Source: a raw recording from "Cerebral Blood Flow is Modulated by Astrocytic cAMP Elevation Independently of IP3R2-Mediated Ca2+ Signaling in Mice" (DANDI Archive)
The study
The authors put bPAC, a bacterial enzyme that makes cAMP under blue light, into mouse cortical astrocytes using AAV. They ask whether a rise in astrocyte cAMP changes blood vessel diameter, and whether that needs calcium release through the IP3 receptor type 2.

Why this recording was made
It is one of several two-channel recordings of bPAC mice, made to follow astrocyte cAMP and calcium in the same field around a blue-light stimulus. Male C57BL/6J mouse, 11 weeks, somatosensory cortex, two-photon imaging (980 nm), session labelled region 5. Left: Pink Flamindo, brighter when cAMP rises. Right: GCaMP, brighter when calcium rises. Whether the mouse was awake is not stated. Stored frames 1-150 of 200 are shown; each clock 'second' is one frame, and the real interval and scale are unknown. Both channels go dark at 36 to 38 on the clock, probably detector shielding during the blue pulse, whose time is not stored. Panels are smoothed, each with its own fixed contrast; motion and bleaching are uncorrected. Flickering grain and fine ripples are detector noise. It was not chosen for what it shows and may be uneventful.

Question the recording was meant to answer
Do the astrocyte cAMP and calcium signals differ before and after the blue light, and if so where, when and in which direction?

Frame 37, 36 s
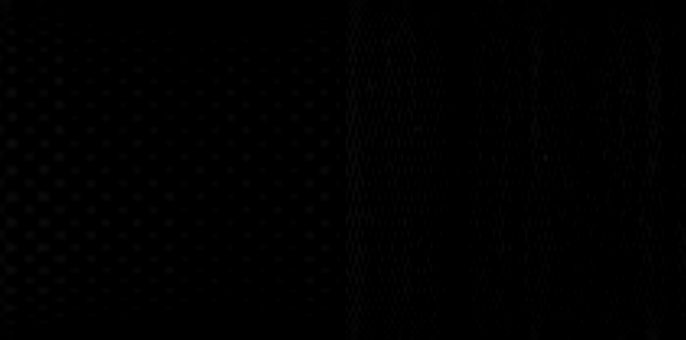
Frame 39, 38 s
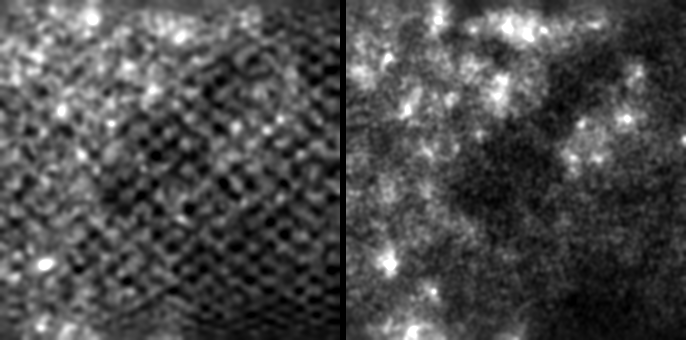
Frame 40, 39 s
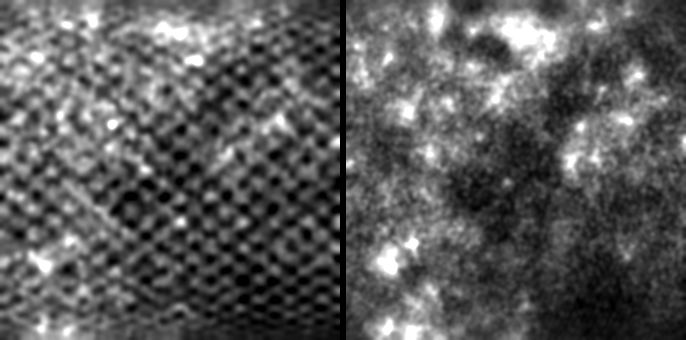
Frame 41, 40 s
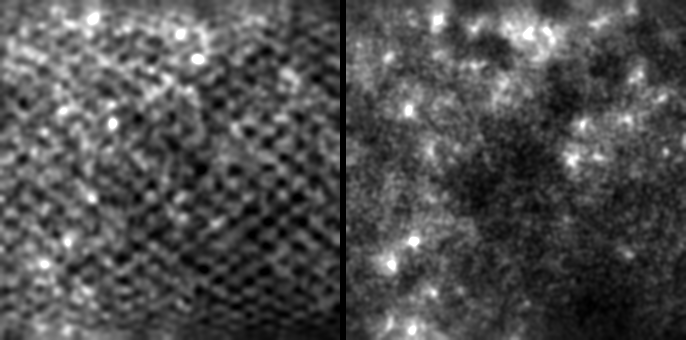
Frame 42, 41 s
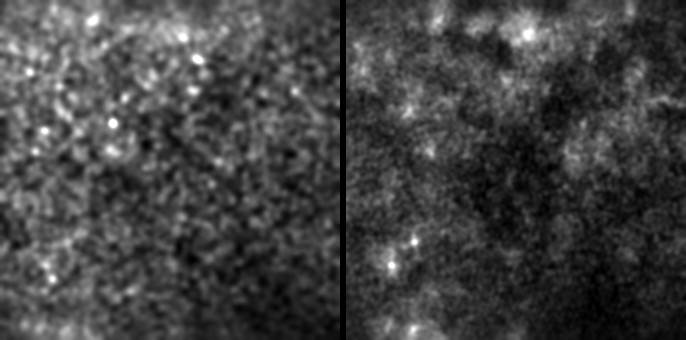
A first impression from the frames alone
Field-wide astrocyte calcium transient on return from the dark period, without a travelling front. Frames: GCaMP is already high when the tissue reappears at 38 s, peaks at 39 s (measured in the notes at nearly 2.5 times baseline), and is near baseline by about 44 s. Bodies stay in place, and a similar sideways shift at 82 s gives no rise. Knowledge: cAMP is not the classical trigger of IP3R2 release, which normally follows Gq signalling. Inference: near-simultaneous recruitment suggests a common trigger, such as bPAC-made cAMP in many cells, rather than one wave spreading from a source. Startle, or blue light acting without bPAC, remains possible, and the onset is hidden.

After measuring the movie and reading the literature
Blue-light pulse followed by field-wide astrocyte calcium surge
In all 5 two-channel recordings opened (only 2 brain fields), astrocyte calcium brightness across nearly the whole field is 2.1 to 2.7 times its resting level when the detectors reopen after the presumed blue-light pulse and then falls within a few frames, but whether the light-driven enzyme, startle or the light itself is the cause was not tested.

What is not tested comes first: no movie without bPAC, with the eyes shielded or without IP3R2 was available, so the cause of this response cannot be shown here.

What is seen is clear. When the picture returns after a two-frame blackout, GCaMP is 1.85, then 2.47 times baseline, and is close to baseline by clock 44, with a small remainder of about 5% for ten more frames. All 100 image blocks rise and 95 peak together, though out-of-focus light may help fill dim areas. The same rise, 2.1 to 2.7 fold, follows in 5 of 5 two-photon sessions, but these cover only two fields. Spatial smoothing and excerpting of the clip could not create it. Detector recovery is unlikely: the second frame exceeds the first in four of five movies, and a one-frame blackout in rec_16130350 is followed by no rise. That is a single case, possibly unlit.

'Without a travelling front' needs narrowing. No front is resolved and the onset is hidden. The left third leads the right by a fraction of a frame in four of five movies and lags in the fifth; one spontaneous event has the same order.

The reader's proposal, bPAC-made cAMP as common trigger, is my preferred explanation at about 60%. Supporting it, rec_16130344 responds fully with almost no displacement, and nine displacement bouts away from the pulse never exceed 1.38 times baseline. An anaesthetised one-photon movie also brightens beyond its pulse, though its red sensor may photoactivate.

Several measurements go against it or fail to help. The red cAMP channel jumps at once to 1.40, but mostly in proportion to green, which suggests bleed-through; the match to spontaneous events is weak and one event shows almost no red change. A residue that could be cAMP is present in three of five movies and absent in two. Two of five sessions are displaced at reopening, and seven of nine displacement bouts are followed by calcium rises. Startle, which raises astrocyte calcium with little cAMP, therefore keeps about 28%. Blue light alone did not raise astrocyte calcium in naive mice.

The finding is ordinary. The recording was made to measure it, and the source title pairs astrocyte cAMP with IP3R2-mediated calcium; the paper could not be opened. The nearest paper opened, PMC4169180, already shows a Gs light receptor raising astrocyte calcium through adenylyl cyclase in culture. What remains is the in vivo case in two fields, very probably covered by the source, and a caution about reading early red signals here as cAMP.

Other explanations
1. Startle or visual response to the light, through noradrenaline (about 28%, alone or contributing). For: startle gives large astrocyte calcium with little cAMP (PMC6981284); the same group ascribes vessel responses of opsin-free awake mice to seeing the LED (PMC10487464); 2 of 5 sessions are displaced at reopening (16130345 2.4 px, 16130348 5.4 px); 7 of 9 later or earlier displacement bouts are followed by calcium rises. Against: 3 of 5 sessions are displaced under 1 px at reopening; the nine bouts reach at most 1.38 x against 2.13-2.74 x after the pulse. A still but aroused mouse is not excluded. Missing test: running, pupil or face record, or light shielded from the eyes.
2. Blue light on astrocytes without bPAC, or heating (about 6%). Against: blue light did not raise endfoot GCaMP6f in naive mice (-4+/-1%, 4 arterioles, 2 mice; PMC5290324). Dose, site and preparation differ.
3. Optical artefact in GCaMP: detector recovery, afterglow, photoswitching (about 4%). Against: the second frame is higher than the first in 4 of 5 movies (in 16130344 the first is slightly higher, 2.44 then 2.32), uneven map, no rise after the one-frame blackout. That blackout was shorter and possibly unlit, so it excludes shutter recovery better than photoswitching.
4. Movement or refocusing (about 2%). Against: grains stay in place, clock 82 displacement gives no rise.

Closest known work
Nearest opened: PMC4169180 (passages): blue light on Gs-coupled opto-beta2AR raises calcium in cultured astrocytes; blocked by SQ22536 and U73122, with opto-receptor responses strongly reduced by apyrase or P2Y1 block. Same: a cAMP route to calcium. Differs: culture and a receptor, against bPAC in living cortex. Left as new beyond it: only the in vivo, field-wide case, which the source paper very probably already covers.
PMC12260423 (source paper, tried, not available).
PMC6981284 (opened, passages): GCaMP and Pink Flamindo in cortical astrocytes; startle raises calcium, prolonged noradrenaline raises cAMP. No bPAC.
PMC10487464 (opened, passages): same group, blue light with shuttered detectors on Opto-alpha1AR astrocytes; calcium through Gq.
PMC5290324 (opened, passages): blue light in naive mice, no astrocyte calcium rise.
PMC5544736 (opened, passages): Pink Flamindo with bPAC in HeLa cells; little rise without bPAC.
PMC12554215 (opened, passages): red-light cyclase in cortical astrocytes; the passages read concern potentiation and blood flow.
PMC13355343 (opened, passages): olfactory bulb, mainly calcium to cAMP.
PMC9161693 (opened, passages): review citing Ujita 2017 on cAMP-dependent astrocyte calcium oscillations (title seen only).
PMC11095934 (opened, passages): photoactivation of mApple-based red sensors.

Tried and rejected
Detector recovery (rejected). Movement or refocusing (rejected). Saturation and display scaling (1.5% of pixels at peak; values converted back to raw units). Smoothing, averaging or excerpting as the source: the supplied clips are spatially smoothed by 2-3 px, resized and cut to the first 150 frames, with one fixed contrast per movie and no averaging over time stated; these cannot make a 2.5-fold whole-field change lasting several frames, although single-plane imaging cannot exclude out-of-focus light spreading it into dim areas, so '100 of 100 blocks' is not a count of cells. Red peak as proof of cAMP (rejected as unproven). Row-scan order as cause of the regional lag (lag is mainly left-right). Spontaneous events as the light event in miniature (map correlation -0.06 to 0.53). A spontaneous lag in 16130345 could not be measured (undefined). Source paper unavailable.

